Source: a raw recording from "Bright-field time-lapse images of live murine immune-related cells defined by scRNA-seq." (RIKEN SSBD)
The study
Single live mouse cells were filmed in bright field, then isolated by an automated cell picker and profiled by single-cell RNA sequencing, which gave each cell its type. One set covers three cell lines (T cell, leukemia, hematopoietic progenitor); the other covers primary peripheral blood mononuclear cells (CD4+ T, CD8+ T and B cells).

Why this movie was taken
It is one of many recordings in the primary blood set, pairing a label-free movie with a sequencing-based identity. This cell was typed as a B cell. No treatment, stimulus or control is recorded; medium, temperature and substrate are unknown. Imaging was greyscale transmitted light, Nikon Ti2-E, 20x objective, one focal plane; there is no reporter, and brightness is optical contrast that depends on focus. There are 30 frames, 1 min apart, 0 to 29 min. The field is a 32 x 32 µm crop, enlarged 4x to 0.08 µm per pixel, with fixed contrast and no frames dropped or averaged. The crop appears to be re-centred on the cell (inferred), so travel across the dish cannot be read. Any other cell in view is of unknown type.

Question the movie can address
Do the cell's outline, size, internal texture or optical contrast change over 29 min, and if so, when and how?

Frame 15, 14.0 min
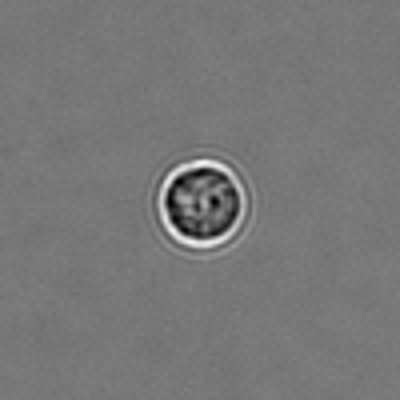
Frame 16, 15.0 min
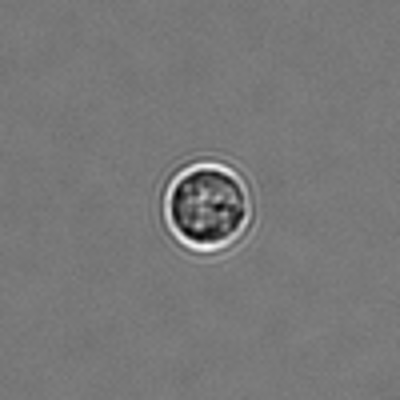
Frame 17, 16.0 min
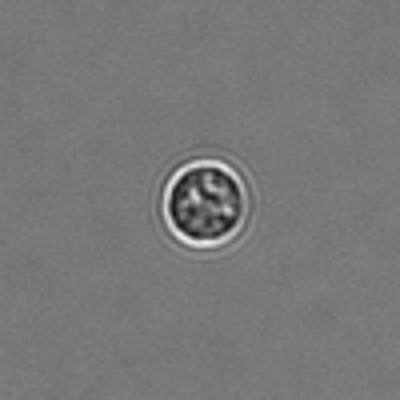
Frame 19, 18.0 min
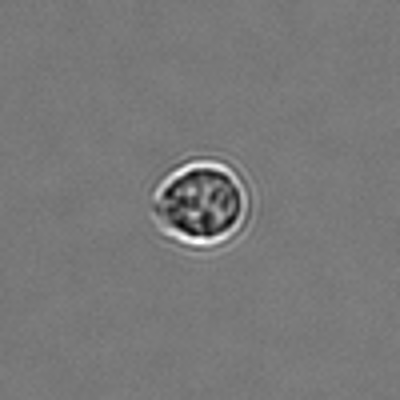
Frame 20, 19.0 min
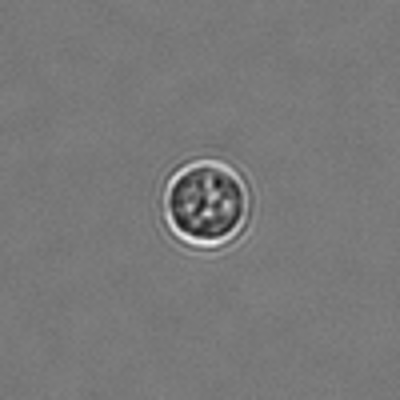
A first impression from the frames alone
A single one-minute tapered tip on an otherwise round B cell, with near-constant volume. Seen: the cell is round at 17 min. At 18 min it is pear-shaped, with straight flanks converging on a blunt left tip where the rim is open and the contents have low contrast. At 19 min it is round again. The notes give about 1 µm of extension and narrowing from 6.5 to 6.1 µm. Treated as a rough ellipsoid, that is nearly volume-conserving, so contents were redistributed rather than gained or lost. Inference: the whole side is drawn into a cone, which fits a brief pseudopod, an abortive polarisation or a pulled tether better than a rounded bleb on an undisturbed sphere. A late, collapsing bleb cannot be excluded at 1 min sampling. The start, peak and retraction are all unsampled.

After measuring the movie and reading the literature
Round blood B cell briefly bulges once
One round, drifting mouse blood B cell shows a blunt, low-contrast bulge on one side in 1 of 30 one-minute pictures and is round in the pictures before and after; brief bulges or tips of varied shape were also seen by eye in all five other recordings opened.

What kind of deformation this is cannot be told from the movie: there is no actin or membrane marker, sampling is once a minute, and the one shape test available failed to discriminate.

What is seen is sound. In 1 of 30 frames of one mouse blood B cell, at 18 min, the left side bulges 0.94 µm beyond a fitted circle; no other frame deviates by more than 0.16 µm, and the cell is round a minute before and after. A separate index of structure just outside the rim also picks out only that frame (25.0 against at most 11.8). Noise and sharpness are normal, and the bulge is present at native pixel size, so enlargement or cropping did not make it.

The first reading needs narrowing. A broad rounded cap fits nearly as well as a cone (0.061 against 0.052 µm), and a pointed cone fits worse. Volume conservation is possible but depends on the assumed axis (136-161 µm³), and the projected area is the largest of the movie. The duration is only bounded to under two minutes in plane; a tip pointing up or down would be missed.

The body narrows across the tip (6.15 µm, others at least 6.31), but by smallest diameter and fitted radius the narrowing is marginal. I give a small self-reversing protrusion about 45% and a bleb about 38%; the reader's preference against a bleb is not established.

The brief says that travel cannot be read, but a faint background pattern gives the crop's path in all 29 steps, about 6.7 µm per minute. The cell kept moving around the event, with an excess toward the tip of 1.4 µm (SD 2.1), which disfavours a lasting tether. Against this, it lagged somewhat toward the tip relative to another plate3 cell in the two preceding steps; whether they were filmed together is unknown. Whether the drift is fluid or stage is unknown too.

In context the event is ordinary. All 5 other movies show brief tips, lobes or irregular outlines by eye, though 0 of 5 show exactly this form. The nearest paper opened, PMC3995717, reports leukaemic B lymphocytes switching between round and irregular forms in under 20 s. What remains is a single further example in a normal blood B cell. The record has no shape analysis and no source paper was located. A slight fall in radius and contrast afterwards is not separable from a steady trend or focus drift. Imaging every few seconds with actin and membrane markers would decide.

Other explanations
(1) Bleb (expanding, or late and collapsing), about 38%, raised from 25% on checking. For: pale contents, lost rim, broad cap fit nearly equal to cone (0.061 against 0.052 µm), and faint round lobes in 2 of 2 T cells. Against: body narrowing and no neck; the T-cell lobes sit outside an intact bright rim, whereas here the rim is open.
(2) Substrate tether or drag, about 6%. Crop travel from the background pattern (29/29 steps matched): 4.8, 4.3 and 7.0 µm for frames 17>18, 18>19, 19>20, median 6.7; excess toward the tip at 18>19 +1.4 µm with SD 2.1. So not held over those minutes, but both steps before the tip are slower than the median. Against my reading: relative to cell plate3_79 the x steps are -2.8 and -2.6 µm (mean -0.4, SD 1.7), a weak leftward lag toward the tip, then dy +4.2 (mean 0.4, SD 1.8). This assumes the two were filmed together, which is unknown. A seconds-long tether is not excluded. The pattern may belong to the camera, in which case stage motion is included.
(3) Flow distortion, about 3%: no unusual speed.
(4) Debris or vesicle at the edge, about 6%: no separate fringe seen, but the tip is pale and only about 3 native pixels high.
(5) Imaging artefact, about 2%.
(6) A longer-lived bulge turned out of plane: compatible with 1 and the main reading; tumbling could not be tested because interior pattern does not persist (0.34 adjacent, 0.32 distant).

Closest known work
Nearest, PMC3995717 (opened passages): human CLL B lymphocytes in culture switch between round and irregular F-actin-rich forms in <20 s. Same: spontaneous, rapidly reversible shape change in B-lineage blood cells. Different: leukaemic, human, high-density culture, actin shown, common rather than 1 frame in 30. What is left as new: only one further example, in a normal mouse blood B cell typed by sequencing, without a mechanism.
PMC9763939 (opened passages): B leukaemia and lymphoma lines under agarose; two lines make dynamic protrusions on the spot. Different: confined, malignant.
PMC7028084 (opened passages): Arp3-depleted mouse CD8 T cells make transient balloon-like protrusions. Different cell and perturbed.
PMC3212573 (opened passages): Dictyostelium in suspension makes pseudopods; side bumps reach the tail in about a minute. Different organism.
PMC8005928 (abstract only): EZRIN and cortical actin in B cells; no such event in the abstract.

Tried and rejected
Threshold mask: missed the pale tip; replaced by a rim trace. First outside-rim index: its zone began 1.0 µm out, so it scored frame 19 only 7.1 against 7.2 in frame 10 and was blind to this tip; it must not be used against a bleb. A nearer zone finds frame 19 (25.0 against at most 11.8) and no other frame. Cap-versus-cone fit: cannot discriminate, as synthetic caps also favour the cone. Lasting change after the event: step against line SS 225/260 (volume), 0.008/0.010 (radius), 1452/1730 (rim contrast); not claimed. Rotation tracking of the interior failed. Rim-trace counts in plate1_76 and plate8_3 are rough because some fitted radii are implausible; plate5_18 has reversed contrast and was judged by eye. My earlier statement that T-cell lobes are mostly one-frame holds for plate3_42, not for plate3_79.

